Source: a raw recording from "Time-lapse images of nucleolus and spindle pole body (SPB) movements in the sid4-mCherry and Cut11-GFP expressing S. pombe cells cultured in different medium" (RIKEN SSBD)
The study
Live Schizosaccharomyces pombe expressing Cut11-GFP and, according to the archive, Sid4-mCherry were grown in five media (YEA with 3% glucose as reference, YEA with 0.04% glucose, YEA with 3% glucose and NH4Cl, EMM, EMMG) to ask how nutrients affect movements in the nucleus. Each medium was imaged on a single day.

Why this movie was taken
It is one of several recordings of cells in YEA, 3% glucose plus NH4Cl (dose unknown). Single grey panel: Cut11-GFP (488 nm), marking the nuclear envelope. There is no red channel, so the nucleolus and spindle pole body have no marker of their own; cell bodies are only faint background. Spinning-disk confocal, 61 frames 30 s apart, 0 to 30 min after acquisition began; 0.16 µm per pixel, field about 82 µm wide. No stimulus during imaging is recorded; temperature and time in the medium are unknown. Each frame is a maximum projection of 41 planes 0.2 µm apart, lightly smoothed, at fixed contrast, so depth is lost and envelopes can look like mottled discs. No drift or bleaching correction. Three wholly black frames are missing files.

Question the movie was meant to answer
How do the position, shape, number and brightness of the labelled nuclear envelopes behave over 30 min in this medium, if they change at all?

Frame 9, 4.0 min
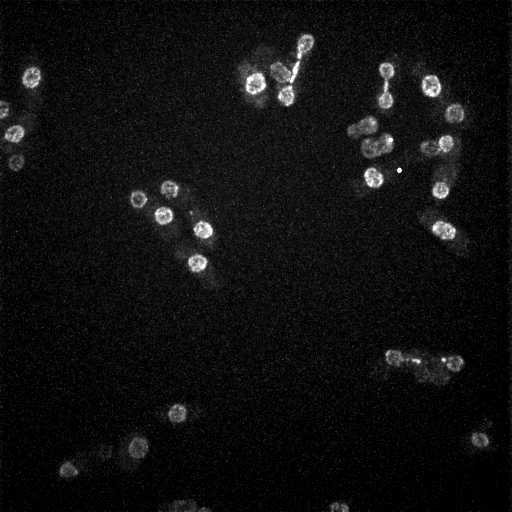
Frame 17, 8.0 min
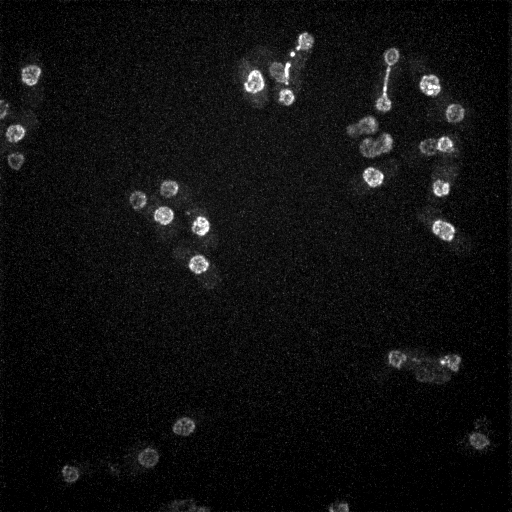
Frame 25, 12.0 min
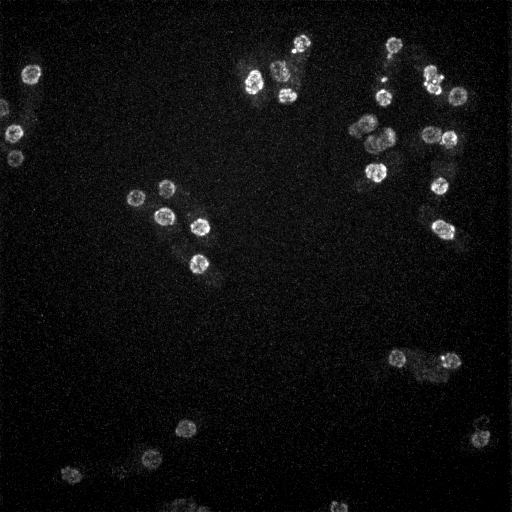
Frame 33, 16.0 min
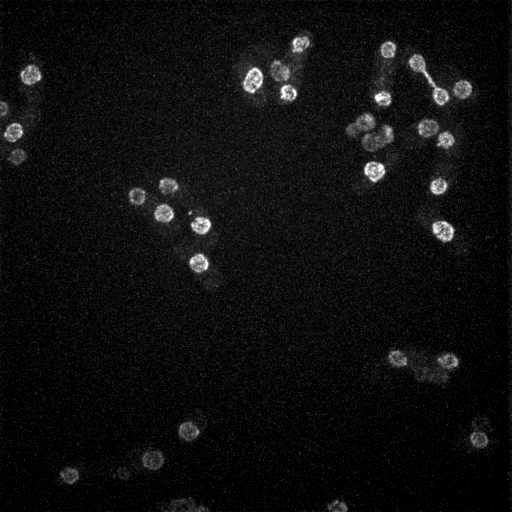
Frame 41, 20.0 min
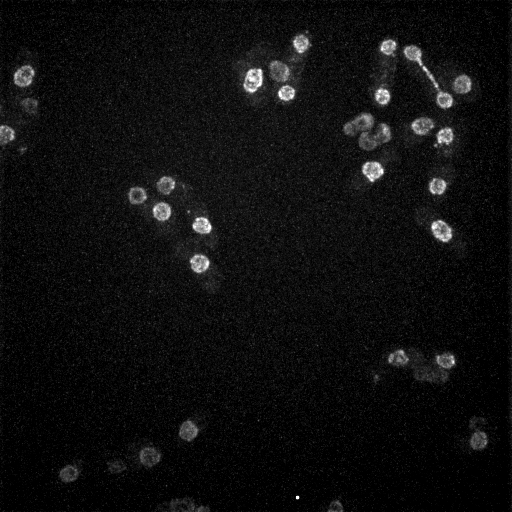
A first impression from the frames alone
Bright Cut11 knobs spread around the nuclear rim just before anaphase and vanish as the envelope stretches. Seen: the rim is crumpled and studded with bright knobs at about 10-12 min. The nucleus pinches at 12 min, is two-lobed at 12.5 min with the knobs largely gone, and is a dumbbell by 13.5 min. The angular nucleus also has a knobbed outline at 0 min and loses it by 3 min as it becomes a dumbbell. Established: fission yeast expands its envelope around mitotic entry and divides with the envelope closed. Inference: the knobs may be membrane folds or pore clusters that store surface for anaphase. The notes report similar stages in other recordings, including reference medium, so ammonium is not needed to explain them.

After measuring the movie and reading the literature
Nuclear envelope often knobbly shortly before nuclear division
In 9 of 10 dividing fission yeast nuclei that were scored, the membrane around the nucleus carried several bright bumps in the minutes before division, but 11 of 47 large nuclei that did not divide also did so for a while, and whether the bumps store membrane was not tested.

The storage idea itself was not tested: these are single-marker, partly saturated projections, so neither surface area nor membrane content could be measured. The nearest available test, whether the share of Cut11 signal in bright spots falls at division, failed: it fell in six and rose in four of ten nuclei (p=0.56).

What is seen is narrower. In the upper-right nucleus, two or three near-saturated knobs lie together from about 2.5 to 9.5 min; the outline then crumples with smaller knobs, three remain around the waist at 12 min and none at 13 min. A neighbour stays smooth in the same frames, so loss of focus is unlikely. The large knobs break up about 1.5 min before elongation, so stretching did not remove them. The angular nucleus does lose its last side knob as its neck forms.

Nine of ten scored divisions averaged at least 2.5 bright spots beforehand; the exception is the reader's own nucleus, where touching, saturated knobs merge in the score. Only 2 of 47 large non-dividing nuclei averaged that over the movie, but about 11 of 47 reached it in their best nine frames, the fairer comparison. Spots fell in number after division in nine of ten and rose towards division in six of eight. All five other movies contain an example, though EMM has one nucleus and ammonium field5 only two pre-division frames. Five of five YEA divisions show that ammonium is not required.

Several points limit this. I chose divisions and windows by eye. Controls were not size-matched, and knob count rises with nuclear area in every movie. Post-division scoring covered a fixed circle and could miss separating daughters. Some non-dividing nuclei stay knobbed for 30 min, and knobs can survive at waist, poles or bridge. A maximum projection does not add layers, but it can brighten edge-on sheets and merges upper and lower faces.

Folds or blebs carrying pores remain the favoured reading, by inference: some knobs protrude, published surface growth in mitosis is about 33%, and the envelope ruffles when no spindle stretches it. Pore clustering without extra membrane and a plain size effect remain open. Spindle poles explain one or two spots only.

The record says nothing on this. The nearest paper opened, PMC8967992, reports pore clusters worsening before division in nem1-deleted cells and leaving through the bridge. What is left as new is a similar count in a strain with no listed mutation.

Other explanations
1) Cut11 or pore clusters with no extra membrane, redistributed at division: 25%. For: compact spots; in nem1-delta, pore clusters worsen as nuclei prepare to divide and enter the bridge (PMC8967992). Against: protruding knobs, crumpled outline. No second nucleoporin or membrane marker to decide.
2) Nuclear size or strain/imaging stress, not mitosis: 15%. For: knob count correlates with area in all six movies (r 0.26-0.56), and all nuclei >=12.8 um2, dividing ones included, average 1.67-3.33, overlapping the dividing range; some non-dividing nuclei are knobbed throughout. Against: counts rise towards division in 6 of 8 nuclei. Not excluded.
3) Edge-on or tightly folded envelope looking bright, without Cut11 enrichment: 10%. A maximum projection does not add separate layers, but a sheet seen edge-on or a fold below resolution looks brighter, and upper- and lower-face knobs merge in one plane.
4) Cut11 at mitotic spindle poles: adds 1-2 spots (known, cited in PMC4813296); cannot give 3 or more knobs or waist knobs. No pole marker here.
5) Ammonium effect: rejected, 5 of 5 scored YEA divisions show it.

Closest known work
Nearest: PMC8967992 (opened by passages): in S. pombe nem1-delta, pore clusters become more severe as nuclei prepare to divide, enter the anaphase bridge with excess membrane, and leave normal daughters; nup132-delta clusters go to spindle poles; ring-like clusters rarely seen in wild type. Same: clustering before division, then redistribution. Differs: mutants. Left as new: only the count in a Cut11-GFP strain with no listed mutation (genotype otherwise unverified).
PMC2953530 (opened by passages): Cut11-GFP ruffling in mitosis without spindle; proposes ER-to-envelope membrane redistribution and expects more ruffling when no spindle stretches the envelope. Differs: spindle-free.
PMC4728079 (opened by passages): surface grows 33% in mitosis through lipin phosphorylation; no knobs in passages read.
PMC4813296 (opened by passages): Cut11-GFP time-lapse, nuclear growth, Cut11 at poles; Fig. 5A could show similar outlines, figure not seen.
PMC7619396 (opened by passages): lipid flux in closed mitosis; no Cut11 or knobs found.
PMC6037054 (opened by passages): NH4Cl suppresses lipid cut mutants; no knobs.
PMC1993828 (abstract only): vesicle-like mechanics of mitotic nuclear shape.
Only open PMC was searched, by title and abstract.

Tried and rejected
First crops in a check were mis-centred for several nuclei and replaced in a check. Small-scale peak count was dominated by normal pore mottling, did not separate nuclei and merged the target with its neighbour after frame 24; replaced by a thresholded score, which does not pick out the reader's own nucleus. Loss of knob signal at anaphase: tested, not supported (6 fell, 4 rose, p=0.56). Conservation of total Cut11 and surface area: not testable from saturated projections. Size-matched control, blind window choice and every division in the movies: not done. Ammonium specificity: rejected.

